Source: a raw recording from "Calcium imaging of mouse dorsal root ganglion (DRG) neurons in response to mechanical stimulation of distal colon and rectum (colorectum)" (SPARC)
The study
The authors keep ganglia connected to the colorectum ex vivo, stimulate the colorectum by distension, mucosal shear and chemicals, and image sensory neurons to characterise the afferents and locate them among ganglia.

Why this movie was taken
It is one of many routine recordings, not chosen for what it shows, and may be uneventful. It shows a T13 ganglion of a female mouse (18.2 weeks, saline group). The stimulus, read from the file name, is fluid flow along the colorectal lining; its onset time is not recorded. VGLUT2 sensory neurons express GCaMP6f (brighter when calcium rises); only a small share of a ganglion's neurons serve the colon. Widefield. Top: fluorescence as deposited, reduced in size. Bottom: same field, aligned, each spot's rise over its baseline relative to its surroundings (black none, white 4%), lightly smoothed in space and time; it hides whole-field changes, and focus shifts, movement or debris can light it up. Rings or crescents when tissue shifts are probably dust on the optics. 175 frames, one in 12 of 2100, cover about 35 s (timed from this mouse's other recordings), so brief events can be missed. Scale not recorded.

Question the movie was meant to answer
Do any neurons in this ganglion change calcium during mucosal shear, and if so which and when?

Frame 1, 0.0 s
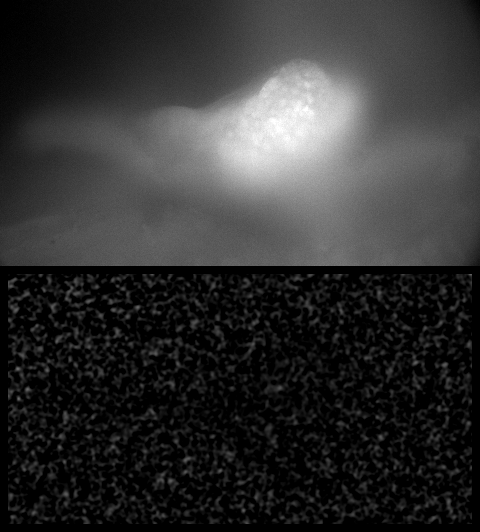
This T13 dorsal root ganglion holds the cell bodies of sensory neurons, packed as rounded, GCaMP6f-bright somata in the part of the ganglion that is in focus; the dimmer bands leading away on either side are probably nerve or root. Each neuron is pseudounipolar: one axon branch runs to the periphery, the other to the spinal cord. From other work, thoracolumbar colon afferents reach ganglia such as this one through the splanchnic nerves. When flow shears the colorectal lining, it can deform mucosal endings directly or prompt epithelial enterochromaffin cells to release serotonin onto them. Spikes then travel to the ganglion and can invade the soma, where voltage-gated channels admit calcium and GCaMP6f brightens. The experiment asks which somata, if any, do this; few are expected to, since most neurons here serve other targets.

At this moment the ganglion appears quiet. The relative-rise map shows only fine speckle, no stronger over the ganglion than over tissue-free background, and no soma-sized spot stands out. The somata's unequal brightness probably reflects differing GCaMP6f expression, resting calcium and depth rather than firing, with out-of-focus light adding haze. Whether flow has begun is unknown, so this is a starting reference, not a proven pre-stimulus state.

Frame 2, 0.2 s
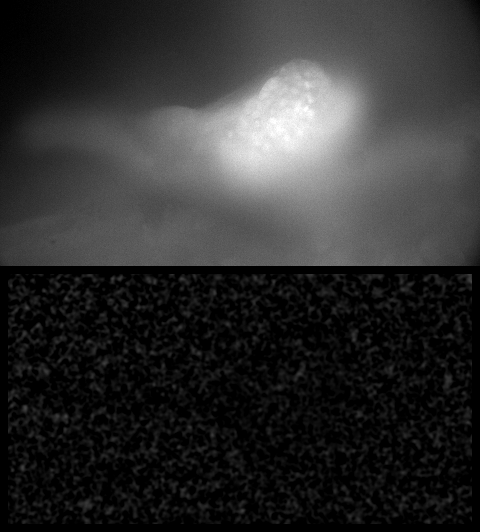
The ganglion's neurons stay quiet over this first fifth of a second: no soma gains a calcium signal that stands out, and the packed cell bodies keep the same pattern of bright and dim. The relative-rise speckle fades a little everywhere, including over tissue-free background, so it is noise (probably the smoothing having more frames to average once past the first) and not neurons lowering their calcium.

The interval is short but not meaningless. In other neurons, GCaMP6f begins to brighten within tens of milliseconds of a spike, so a strong burst invading an in-focus soma could already have begun to show. One or two spikes in a large or deep soma might add too little calcium to rise above the haze. The silence therefore fits either flow that has not yet started or colon afferents that are few, out of focus or not firing; the frames cannot separate these.

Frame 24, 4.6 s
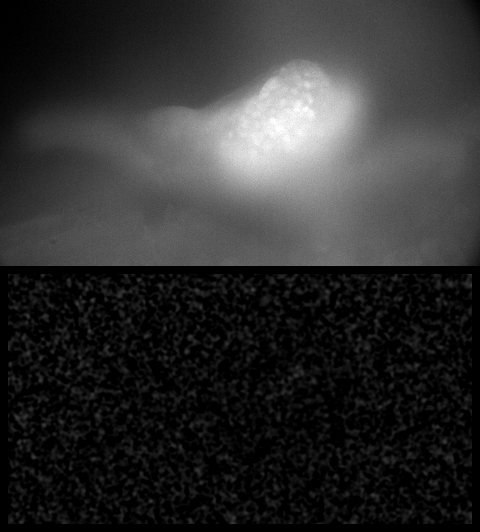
One neuron in the bright central cluster may already be slightly active. Its soma, beside a still brighter one, climbs over the first second and is about 1% above its neighbours at 1 to 2 s, before easing while staying a little raised to 4.6 s. The relative-rise patch there is faint and spreads onto the brighter neighbour, so its outline is uncertain. If it is calcium, a few spikes have probably reached this soma and the cell is still clearing them. A second soma on the far side of that bright neighbour rises by about 1% near 4.0 s for well under a second, too briefly to call.

The ganglion stays in the same focus and moves by only a small fraction of a soma, so drift is a poor explanation for the central patch. Single spikes usually raise GCaMP6f in DRG somata by more than 3%, and the signal returns to baseline within 1 to 2 s (PMC6513768). Strong, continuing discharge in the bright, in-focus neurons is therefore unlikely so far, while activity in deeper, hazier cells could go unseen. Whether flow has started remains unknown.

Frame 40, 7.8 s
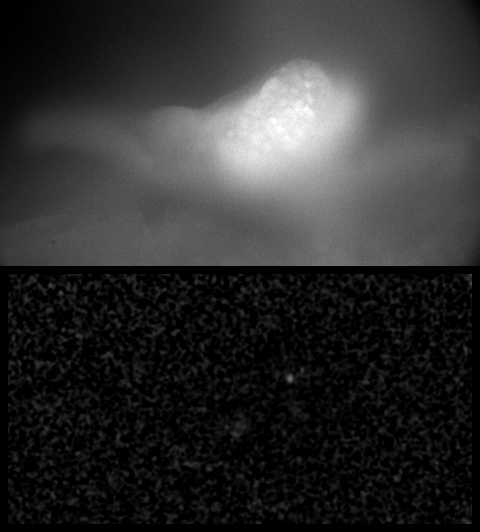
One neuron in the central cluster of somata is probably starting a calcium response. It is the same soma that was faintly raised in the first seconds. It sits about 0.5% above its neighbours until 6.6 s, reaches about 1% by 7.0 s and more than 2% by 7.8 s, now as a compact, soma-sized spot, the first to stand clearly above the speckle. Spikes may be invading this soma and admitting calcium faster than the cell clears it. Haze from neighbouring neurons dilutes the GCaMP6f change, so the cell's own increase is probably larger.

A weaker, broader patch grows over the blurred lower part of the ganglion from about 7 s and is strongest at 7.8 s. It could be one or more deeper, out-of-focus neurons firing at the same time, but it has no soma outline.

The somata are as sharp as before and the ganglion hardly moves, so a focus shift is an unlikely cause. A link to shear cannot be drawn without the onset time.

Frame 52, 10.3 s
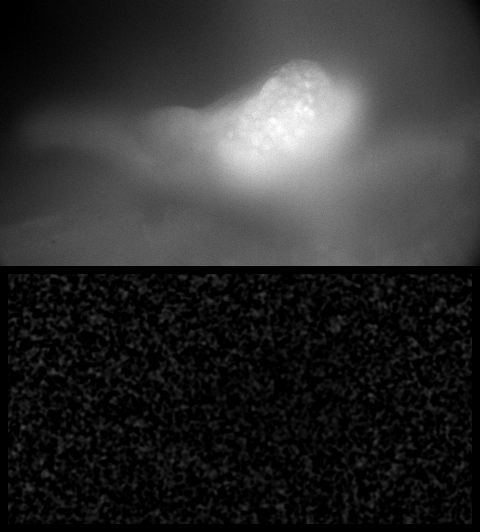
The neuron in the central cluster peaks and then recovers. Its GCaMP6f signal is strongest at about 8.0 s, between 2 and 3% above its neighbours. It is still about 1.5% up from 8.4 to 9.4 s and is close to its resting level by 10.3 s, although the spot sinks into the speckle from about 9.5 s. A rise over about a second followed by a fall over about two fits a short run of spikes. Pumps, exchangers and mitochondrial uptake probably then cleared the calcium. The recovery is close to the 1 to 2 s that GCaMP6f takes in DRG somata after spikes (PMC6513768).

The broader patch lower in the ganglion fades with it over the same two seconds. That shared timing could mean two cells driven together or a disturbance reaching both. The ganglion's focus and position stay steady, so tissue movement is not an obvious cause, and firing is the better reading for the compact, soma-sized spot. By 10.3 s no soma stands out, and no link to shear can be made.

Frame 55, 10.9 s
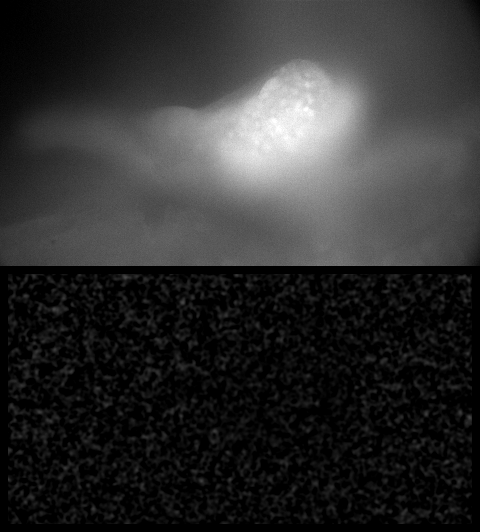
The ganglion's neurons remain quiet through 10.9 s: no soma rises above the speckle in any frame of this interval, and the neuron that brightened between about 7 and 9.5 s does not fire again detectably. That cell has only just finished its recovery, so this half second shows that the burst did not run straight on into repeated discharge and little more.

The speckle is, if anything, fainter over the bright ganglion than over the dim surroundings, probably because more light makes the relative noise smaller. A soma-sized rise of about 2% like the earlier one should therefore show here, so its absence is informative for in-focus cells. Sparse spikes, or responses in deeper neurons blurred by haze, could still be missed, and the timing of flow remains unknown.

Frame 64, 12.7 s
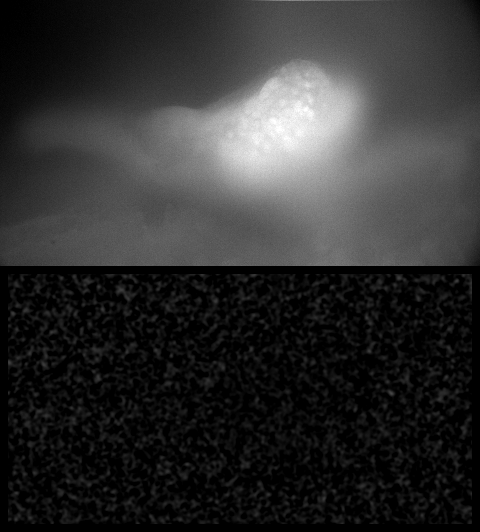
The ganglion's neurons remain at rest through 12.7 s: no soma rises above the speckle in any frame, and the neuron that brightened between about 7 and 9.5 s stays near baseline. That cell has now been silent for about 2 s since it recovered, so if its signal was a real transient, it was not the first of a closely spaced series. The brief flecks elsewhere do not persist at one place and are no stronger over cell bodies than outside them, so they are noise.

A small point beside that neuron gains somewhat under 1% over these two seconds, too little to stand out in the relative-rise map. The somata keep the same sharpness and position, so the quiet is not a loss of focus. It fits flow not yet begun, or colon afferents that are absent from the focal plane or unresponsive to shear.

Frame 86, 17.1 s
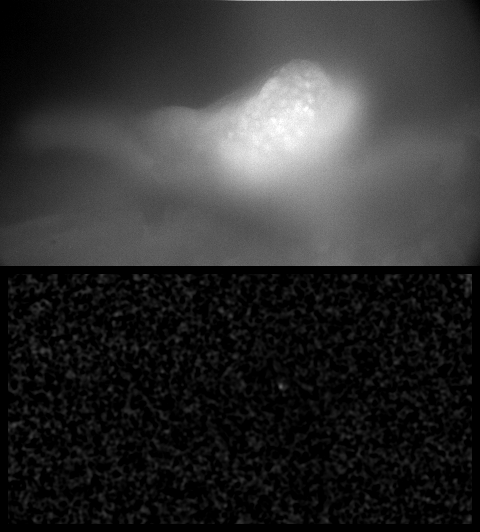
A small point in the central cluster of somata brightens steadily while every other cell stays near speckle level. It has been climbing since about 11 s, shows as a trace in the relative-rise map at about 16 s and is a compact spot by 17.1 s. It is not the neuron that peaked at 8.0 s, since it lies more than a soma's width from that cell, at the margin of another bright soma.

The point is only about a third as wide as a typical soma. Calcium entering a firing soma should brighten most of the cell body, as the 8.0 s signal did, so this looks less like spikes invading a soma. A rise spread over more than 5 s is also slow for GCaMP6f, which follows single spikes in DRG somata within fractions of a second. A thin process such as an axon stem, a small neighbouring structure, or a bright granule moving slightly within the cell are all guesses. The somata keep their sharpness, so general refocusing does not explain it. Without a flow time, shear cannot be named as the cause.

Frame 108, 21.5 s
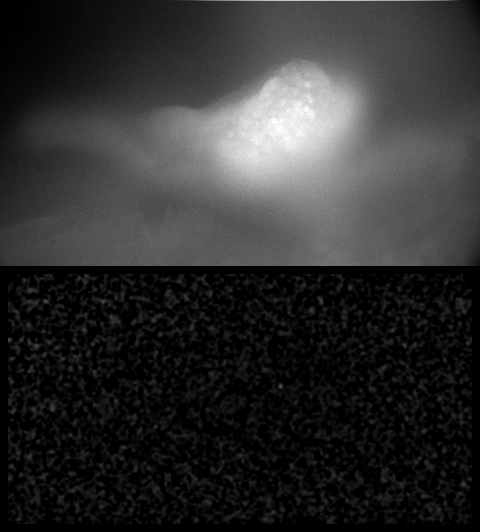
The small point in the central cluster keeps brightening until about 19.7 s, then dims from about 20.3 s and is clearly fainter, though still raised, at 21.5 s. It stays in one place and remains about a third of a soma wide throughout. At its centre it is about 5% brighter than it was around 10 s, while the soma it adjoins hardly changes.

If this is calcium, the cell is holding it in a small compartment for many seconds, since a spike train in the soma would be expected to light up the whole cell body. Slow clearance alone is an awkward explanation, because GCaMP6f in DRG somata usually recovers within 1 to 2 s of a spike (PMC6513768), so firing would have to continue. Random noise is ruled out, and the steady sharpness of the neighbouring somata argues against a shift of the whole tissue, but small local movement of a bright structure is still possible.

No other soma joins in, so there is no sign of a recruited group of shear-sensitive afferents, and the flow's timing remains unknown.

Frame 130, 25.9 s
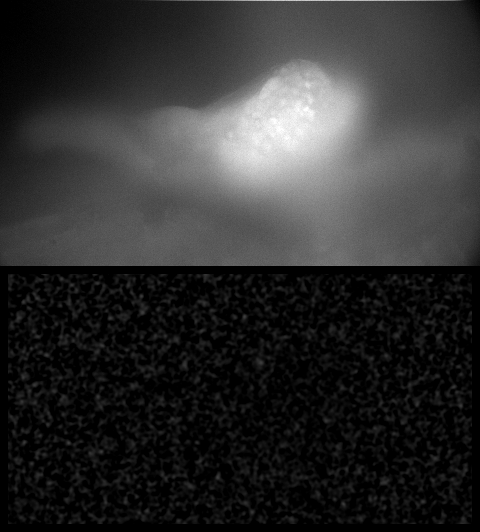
A weakly active neuron may lie at the ganglion's upper margin. A soma-sized patch rises there from about 22 s, is strongest at about 23.3 s at roughly 1%, and fades over the next two to three seconds, still faint at 25.9 s. A quick rise and slower fall suit a short calcium transient. The patch sits on the steep edge between bright ganglion and dark surroundings, where a movement of a small fraction of a soma could produce about half of it, so firing there remains a guess.

The small cell body at the edge of the in-focus somata, on the side facing the root- or nerve-like band with the rounded bump, also rises by about 1% near 23 s and soon dims, barely above the noise.

The small point in the central cluster goes on fading. It drops out of the relative-rise map after about 22.5 s but is still brighter at 25.9 s than it was around 10 s. This slow decline, over more than 5 s, again suits poorly a soma clearing calcium after a few spikes. No group of neurons responds together, leaving shear-evoked firing undemonstrated.

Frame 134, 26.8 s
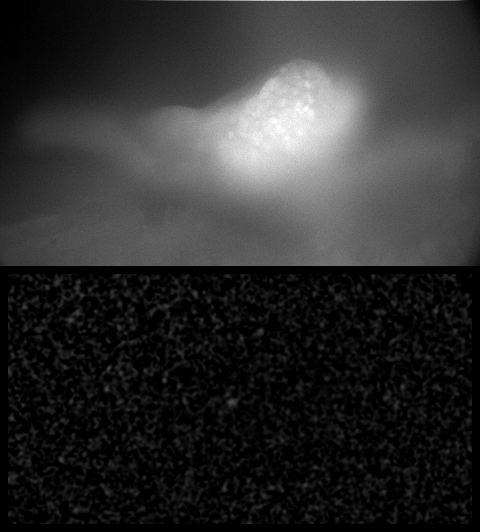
One neuron at the edge of the in-focus somata, on the side facing the dim nerve- or root-like band with the rounded bump, is probably starting a calcium response. A trace appears over it at 26.6 s and becomes a compact spot at 26.8 s, the strongest over the ganglion, though only about 1 to 2%. It coincides with a small, distinct cell body, the one that rose faintly near 23 s. If real, spikes are probably invading this soma and admitting calcium; a rise over a few tenths of a second suits the start of a burst. Two frames cannot establish that, but the ganglion moves too little to brighten this cell by more than about 0.2%, and neighbouring edges stay dark.

The weak patch at the ganglion's upper margin is lost after 25.9 s, so any activity there was brief. Another fleck at 26.8 s lies just outside the ganglion's edge and is unlikely to be a soma. Whether shear drives the new candidate remains unknown.

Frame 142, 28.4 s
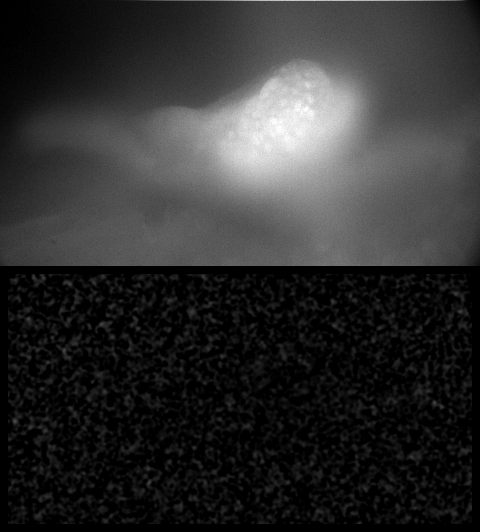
The neuron at the edge of the in-focus somata holds its calcium response for a little over a second and then begins to recover. Its whole cell body is about 1.8% above its early level from 26.8 to 28.0 s, and the signal has eased to roughly 1% by 28.4 s, when the spot is lost in the speckle. A quick rise, a short plateau and a fall suit a brief burst of spikes followed by clearance. The dips at 27.4 to 27.6 s are little larger than the frame-to-frame noise, so they do not show that the cell fired twice.

The small cell body is itself less distinct at 28.4 s than at 26.8 s, as expected when its own GCaMP6f dims, while the sharpness of the somata as a whole is unchanged. The signal therefore looks more like calcium in one neuron than a focus shift, although it remains small. No other soma joins in, and by 28.4 s none stands out, leaving shear-evoked activity undemonstrated.

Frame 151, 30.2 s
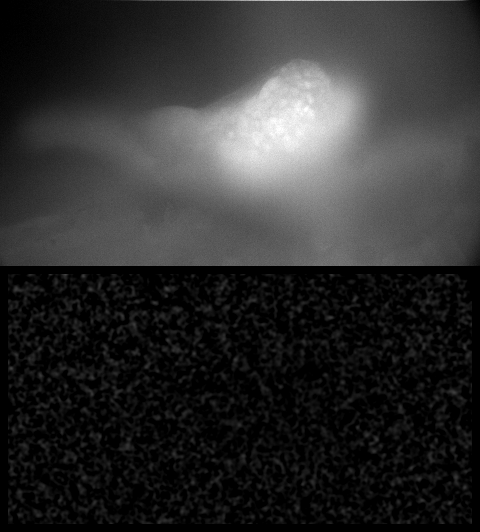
The neuron at the edge of the in-focus somata has not fully cleared its calcium. It averages about 1.2% above its early level between 28.0 and 29.6 s, with a weak trace in the relative-rise map from about 29.0 to 29.4 s, and is still nearly 1% up around 30 s. Slow clearance of the 27 s load, or a few further spikes topping it up, could each do this; the small bump at 29 s is too close to the noise to choose between them. GCaMP6f in DRG somata usually recovers within 1 to 2 s (PMC6513768), which slightly favours some continued firing.

The ganglion's sharpness and position do not change, so movement is not a good explanation for a signal confined to one cell body. No other soma shows a clear response, so there is still no sign of a group of afferents recruited by shear.

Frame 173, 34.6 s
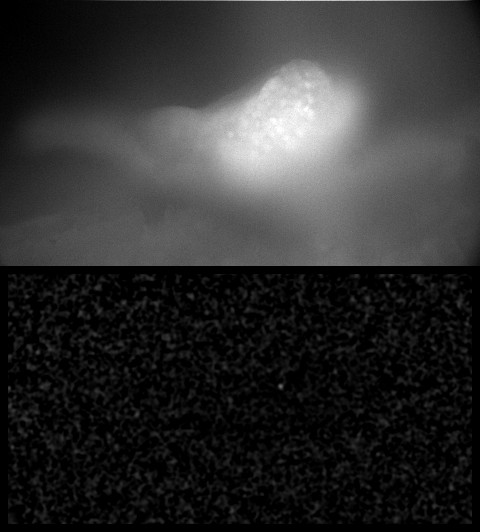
The small point in the central cluster brightens again as the recording nears its end. It reappears in the relative-rise map from about 31.2 s, is strongest near 32.8 s and is still clearly raised at 34.6 s. It lies at exactly the site that peaked near 19.7 s and is again about a third as wide as a soma, so one small structure has slowly waxed twice. A neuron active intermittently is possible, but calcium entering a firing soma should light up more of the cell body.

The somata are no sharper at 34.6 s than at 30.2 s, so refocusing of the whole cluster does not explain it. Movement of one bright structure, or calcium held in a small compartment such as a process, both remain guesses.

The neuron at the edge of the in-focus somata shows no new transient but stays about 1% above its early level. No other cells join in, and no shear response is demonstrated, because flow onset is unknown.

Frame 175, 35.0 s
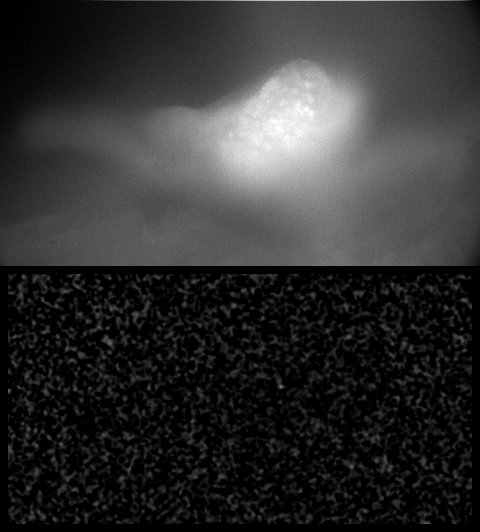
The small point in the central cluster keeps its raised signal to the end of the recording, about 4 s after its reappearance. It seems less prominent at 35.0 s only because the speckle strengthens everywhere, outside the ganglion too, probably because the smoothing has fewer frames to average there; the point itself does not dim. The recording ends before any decay can be followed.

Over the 35 s, two soma-sized signals look most like calcium in single neurons: one in the central cluster, faint in the first seconds and peaking near 8.0 s, and one at the edge of the in-focus somata from 26.8 s. The central point is brighter at its centre but narrower than a soma and slower than GCaMP6f usually is in DRG somata, so it is a weaker case for firing. The other candidates were briefer or weaker, and no group of neurons responded together. Without the flow onset, none can be called shear-sensitive, and deep or sparsely firing colon afferents could have been missed.

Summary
This T13 ganglion houses pseudounipolar sensory neurons. Spikes from the periphery can invade their somata and open voltage-gated calcium channels, and the calcium that enters brightens GCaMP6f. From other work, shear can excite colon afferents directly or through epithelial serotonin, but mucosal afferents are only about 4% of mechanosensitive afferents in the mouse splanchnic nerve (PMC6288476). Over 35 s nearly all in-focus somata stayed at baseline.

Two soma-sized signals look most like calcium in single neurons. One soma in the central cluster was about 1% up at 1 to 2 s, peaked at 2 to 3% near 8.0 s and recovered by about 10.3 s. A small soma at the edge of the in-focus cells rose by about 1.8% from 26.8 to 28.0 s, then stayed about 1% up to the end. A third signal, a point a third of a soma wide, lies beside the first neuron. It climbed from about 11 s, peaked near 19.7 s at about 5% in its centre, faded, and rose again from about 31 s until the end. Weaker patches appeared low in the ganglion near 8 s and at its upper margin near 23 s.

The somata kept the same sharpness and moved by a small fraction of a cell, so focus and drift do not explain the two soma-sized signals. No group of neurons responded together.

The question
The movie answers only partly. One or two neurons probably changed calcium. The best candidates are the central soma, seen at 7.8 s and gone by 10.3 s, and the edge soma, seen at 26.8 s. Both rises were small and slower than the 3% within 0.2 s used as a spike criterion in a similar preparation (PMC6513768), although haze dilutes them. The central point, visible at 17.1 and 34.6 s, is weaker evidence because it is narrower than a soma and changes slowly.

No response can be assigned to shear without the flow onset. The movie argues against strong, widespread activation of in-focus neurons. It cannot exclude sparse spikes, deep responders, or flow that began late or outside the recording.

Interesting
1. The edge soma also brightened in another shear recording of this ganglion, by about 7% and again after about 26 s. It may be a shear-responsive afferent seen out of its best focal plane here. Confidence is moderate that this cell can fire and low that shear drives it. Repeated flow at a recorded time, at both depths, would test this.

2. The central point also rose by about 3% late in two distension recordings of the same ganglion, so it is not specific to shear. It could be a neuronal process, another small cell or a moving bright structure. Confidence in any of these is low. Confocal imaging with a calcium-insensitive reference label would separate calcium from movement.

3. Neighbouring somata differed lastingly in brightness, the brightest clustering centrally. This could reflect neuron subtype, GCaMP6f expression or resting calcium, although depth and haze contribute. I am confident of the difference but not of its cause. Confocal imaging, subtype and GCaMP staining, and a high-potassium challenge at the end could distinguish these and show which silent cells are able to respond.

